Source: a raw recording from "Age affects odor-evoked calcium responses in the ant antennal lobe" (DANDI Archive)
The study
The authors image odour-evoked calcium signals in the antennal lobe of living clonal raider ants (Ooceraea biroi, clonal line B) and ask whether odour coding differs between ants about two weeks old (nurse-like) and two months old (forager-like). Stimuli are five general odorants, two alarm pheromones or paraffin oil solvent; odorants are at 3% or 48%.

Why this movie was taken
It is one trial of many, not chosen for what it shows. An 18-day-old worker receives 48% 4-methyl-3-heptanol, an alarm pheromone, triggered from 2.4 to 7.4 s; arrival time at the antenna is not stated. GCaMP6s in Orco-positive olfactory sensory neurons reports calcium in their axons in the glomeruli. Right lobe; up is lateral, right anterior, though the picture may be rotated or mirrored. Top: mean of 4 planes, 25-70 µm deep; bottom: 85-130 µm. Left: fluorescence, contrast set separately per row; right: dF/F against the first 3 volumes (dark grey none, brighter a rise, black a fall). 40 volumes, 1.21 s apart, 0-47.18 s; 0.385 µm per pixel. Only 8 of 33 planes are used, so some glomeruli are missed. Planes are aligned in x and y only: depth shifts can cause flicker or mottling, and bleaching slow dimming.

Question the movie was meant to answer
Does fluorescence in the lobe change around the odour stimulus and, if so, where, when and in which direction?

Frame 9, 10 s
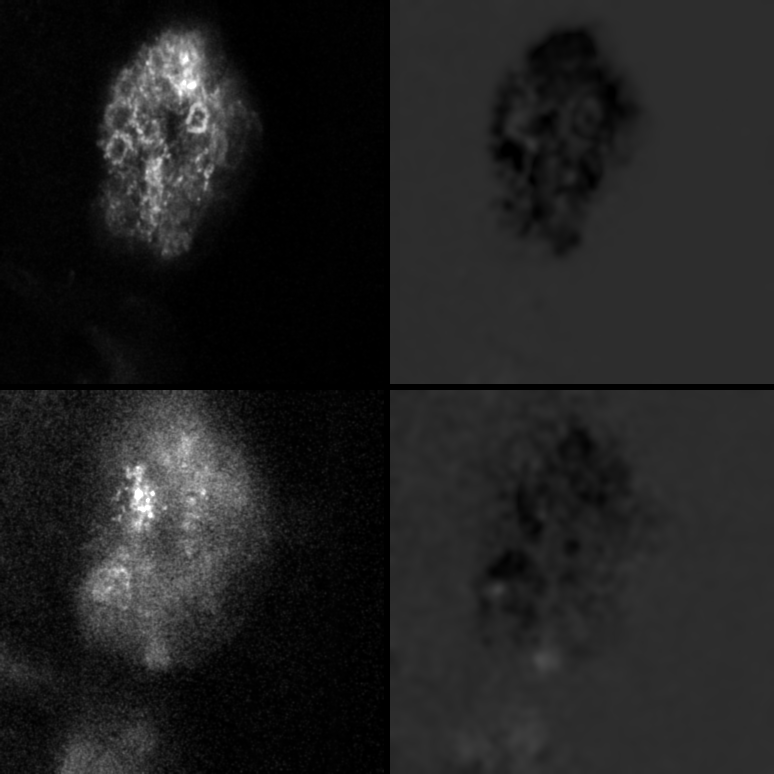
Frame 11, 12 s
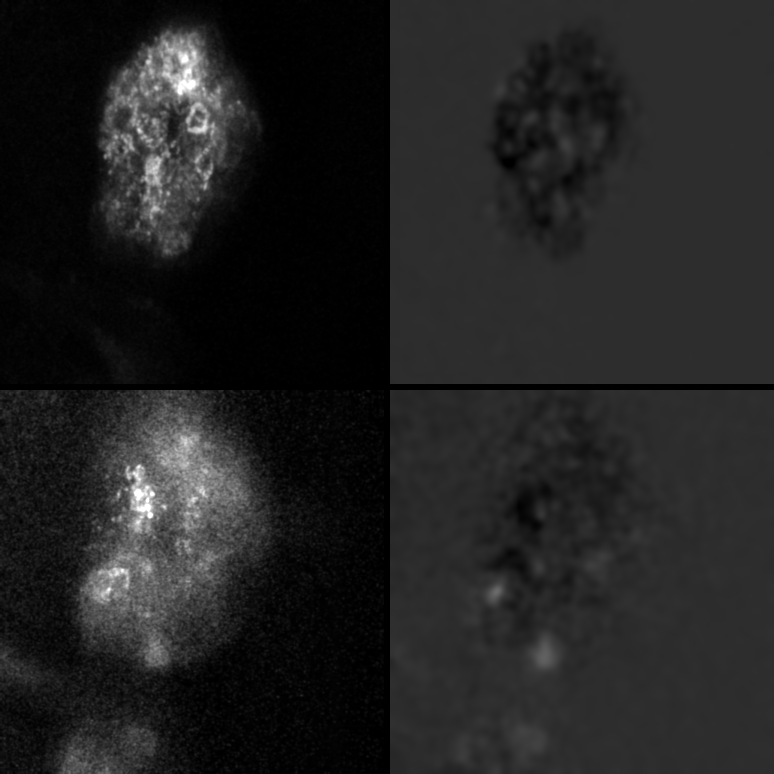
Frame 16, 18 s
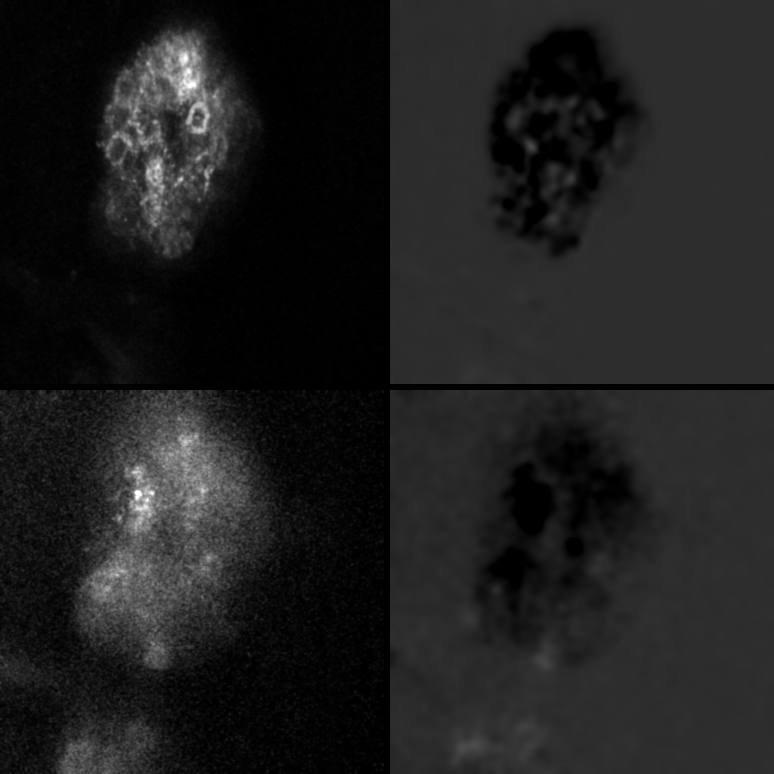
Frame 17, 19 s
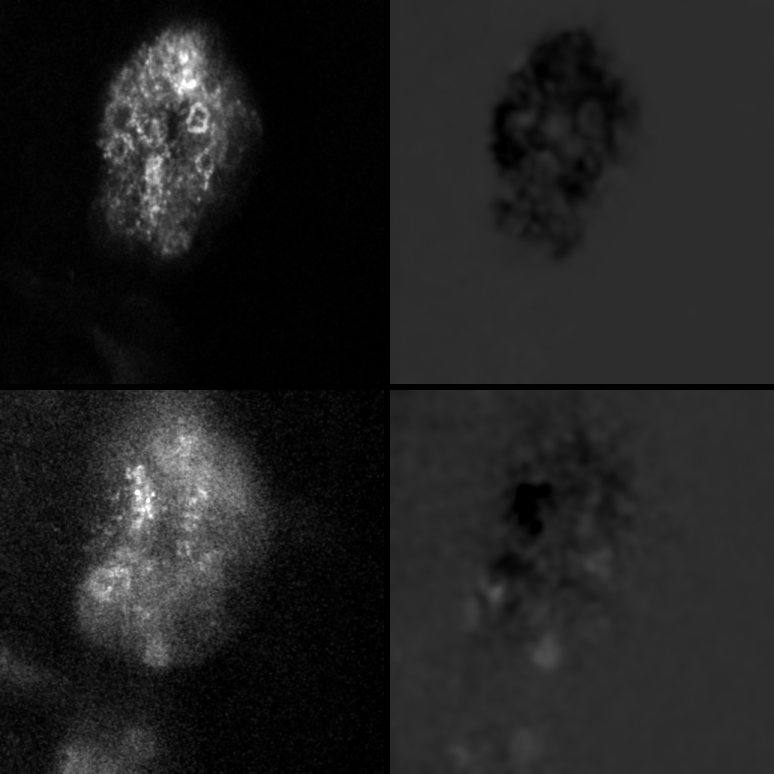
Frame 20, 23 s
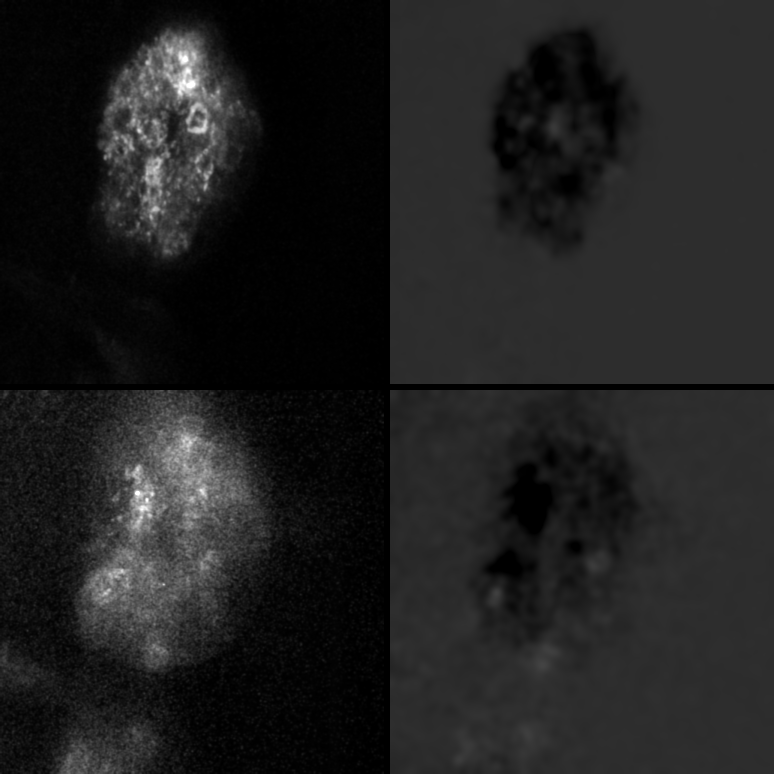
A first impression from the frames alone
Delayed, focal and long-tailed calcium rise, the best candidate alarm-pheromone response. Seen: a compact patch rises above baseline by about 8 s, is strongest around 11-13 s (about 65% by the earlier notes), stays visible through the 18 s displacement, weakens by 23-25 s and is gone by 29 s. It is low at 6 s but raised at 10 s, although the shallow ring pattern suggests nearly the same brain position. Known: GCaMP6s decays over seconds at most, and alarm pheromones activate few glomeruli in this species. Inference: a 5 s pulse delayed by about 5 s explains the onset, but the visible tail of roughly 10 s or more beyond its expected end suggests lingering odour, sustained receptor firing or slow calcium clearance. Recurrence in another pheromone trial of this ant, with absence in its solvent trial, supports an odour response.

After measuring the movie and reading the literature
Ant alarm-pheromone response is real, delayed and long-lasting
One small spot in the ant's smell centre brightens a few seconds after a 5-second puff of alarm scent and takes some 15 seconds to fall by half; it appears in 4 of 4 trials with that scent (3 ants) and not in the 1 plain-solvent trial available, but whether the slow fade comes from scent clinging to the apparatus or from the nerve cells was not tested.

What cannot be settled comes first: no recording of odour at the antenna, no other odour in this ant, one solvent trial, and 8 of 33 planes without depth registration. The cause of the slow fade is therefore untested.

What is seen is firm. In 4 of 4 trials with 4-methyl-3-heptanol, across 3 ants, a spot about 9-11 um across at the medial edge of the deep lobe brightens after a delay and fades slowly; in the main trial it is at baseline at 7.3 s, +35% at 8.5 s and +87% at 13.3 s, and passes half at 24 s once neighbouring neuropil is subtracted. None of 300 equal regions elsewhere in that lobe reaches it. The same place in the solvent trial, found by matching baseline images, changes by -5%. Depth may differ slightly there. A 3% isopropanol trial in another ant is also flat.

Averaging four planes could hide or dilute neighbouring glomeruli and mix in depth motion. A motion model fitted outside the response leaves +0.69. One fitted to all frames absorbs much of it (R2 0.75), but so do motion components taken from other movies (up to 0.83), so that test cannot judge. Recurrence and the solvent trial make an artefact unlikely, not impossible. Rigid drift explains the dip at 18 s and, with bleaching, the late fall below zero.

The delay is ordinary: the source paper states a 3 s delivery delay and averages peaks over frames 9-14, 9.7-15.7 s. It reports sparse alarm-pheromone responses and, by its caption, plots the time courses of six such glomeruli. This spot is probably one of them, by inference.

The tail could be lingering odour (about 50%), sustained firing (25%) or slow calcium clearance (20%). Adsorption in tubing produced sustained pheromone responses in moth work (PMC11449909), while flies show prolonged sensory-axon calcium even with measured pulses (PMC5960692). I withdrew one argument for washout: the near-equal decay constants, 11.6-12.9 s, spread to 9.6-17.4 s without a baseline correction. Unequal widths among spots in one trial point the other way, but are confounded.

A spot outside the lobe brightens in step in both pheromone trials of this ant (r = 0.93 and 0.97); a mirror glomerulus is only a guess.

Overall: a clean repeat of what PMC11265976 reports, with a tail whose cause these movies cannot decide.

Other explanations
1. Depth motion or bleaching makes the rise: about 4%. For: the all-frame motion fit absorbs R2 0.75 of the trace, though wrong-movie components do so too; planes are not registered in depth. Against: 4 of 4 recurrence, flat solvent trial, null ROIs, outside-window fit. Motion and bleaching do shape the trace (18 s dip, fall below zero late).
2. Air-switch or mechanical response: about 3%. Against: 1 of 1 solvent trial flat, one trial only.
3. Sustained sensory-neuron firing as the main cause of the tail: about 25%. For: prolonged sensory-axon calcium with nearly rectangular, PID-checked pulses in Drosophila (PMC5960692); residual sustained firing in moths with a low-adsorption device (PMC11449909). Not separable here from lingering odour.
4. Slow sensor or calcium clearance as the main cause: about 20%. Against: GCaMP6s is generally known to decay in about 1-3 s, and with 1.5 or 3 s assumed, estimated drive is still 0.56 or 0.55 at 21.8 s. Slow calcium removal in axons is untested.
5. Remaining 5%: baseline-model and sampling error. Sampling at 1.21 s may shift onset by about 1 s but cannot make a 15 s width.

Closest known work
Nearest: PMC11265976 (opened): same data, odour and analysis window; differs only in not commenting, in the passages read, on the pheromone offset. What is left as new is a measured tail in 4 trials of unknown cause, and a tentative spot outside the lobe. 
PMC11449909 (opened, passages): moth pheromone sensory neurons; earlier sustained responses attributed to odour adsorbed in tubing, with a remaining sustained component; spikes, not calcium, and a low-adsorption device. 
PMC5960692 (opened, passages): Drosophila sensory-axon calcium, on, off and prolonged after offset with PID-checked pulses; most excitatory responses returned to baseline within the recording; other odours. 
PMC2841603 (opened, passages): Camponotus fellah projection neurons return to baseline over several seconds after a 1 s odour; other cell type and dye. 
The authors' earlier study (ref. 18 of the paper): not found by search, one attempted id not in the collection, so untested. 
PMC13733831 (short record opened): no match for alarm.

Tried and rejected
All-frame motion regression went against the reading but was shown uninformative by using other movies' components. Uniform decay as evidence for washout: withdrawn, depends on the baseline model; bootstrap 95% ranges with the linear correction are 9.4-13.1, 10.6-13.7, 10.1-13.7 and 11.0-14.0 s. Free-offset fits: tau 18.9-28.3 s, poorly constrained. Comparing tails of several spots within a trial: ant C deep spots 12.1-31.5 s wide, which would argue against one common washout curve, but unequal sensitivity and motion prevent a decision. Shallow 'responses' in ants B and C follow motion. The first solvent ROI was placed by eye about 11 px off; redone by image matching, still flat. Nine searches found no paper on alarm-pheromone offset in ant sensory axons. A check failed (software error).

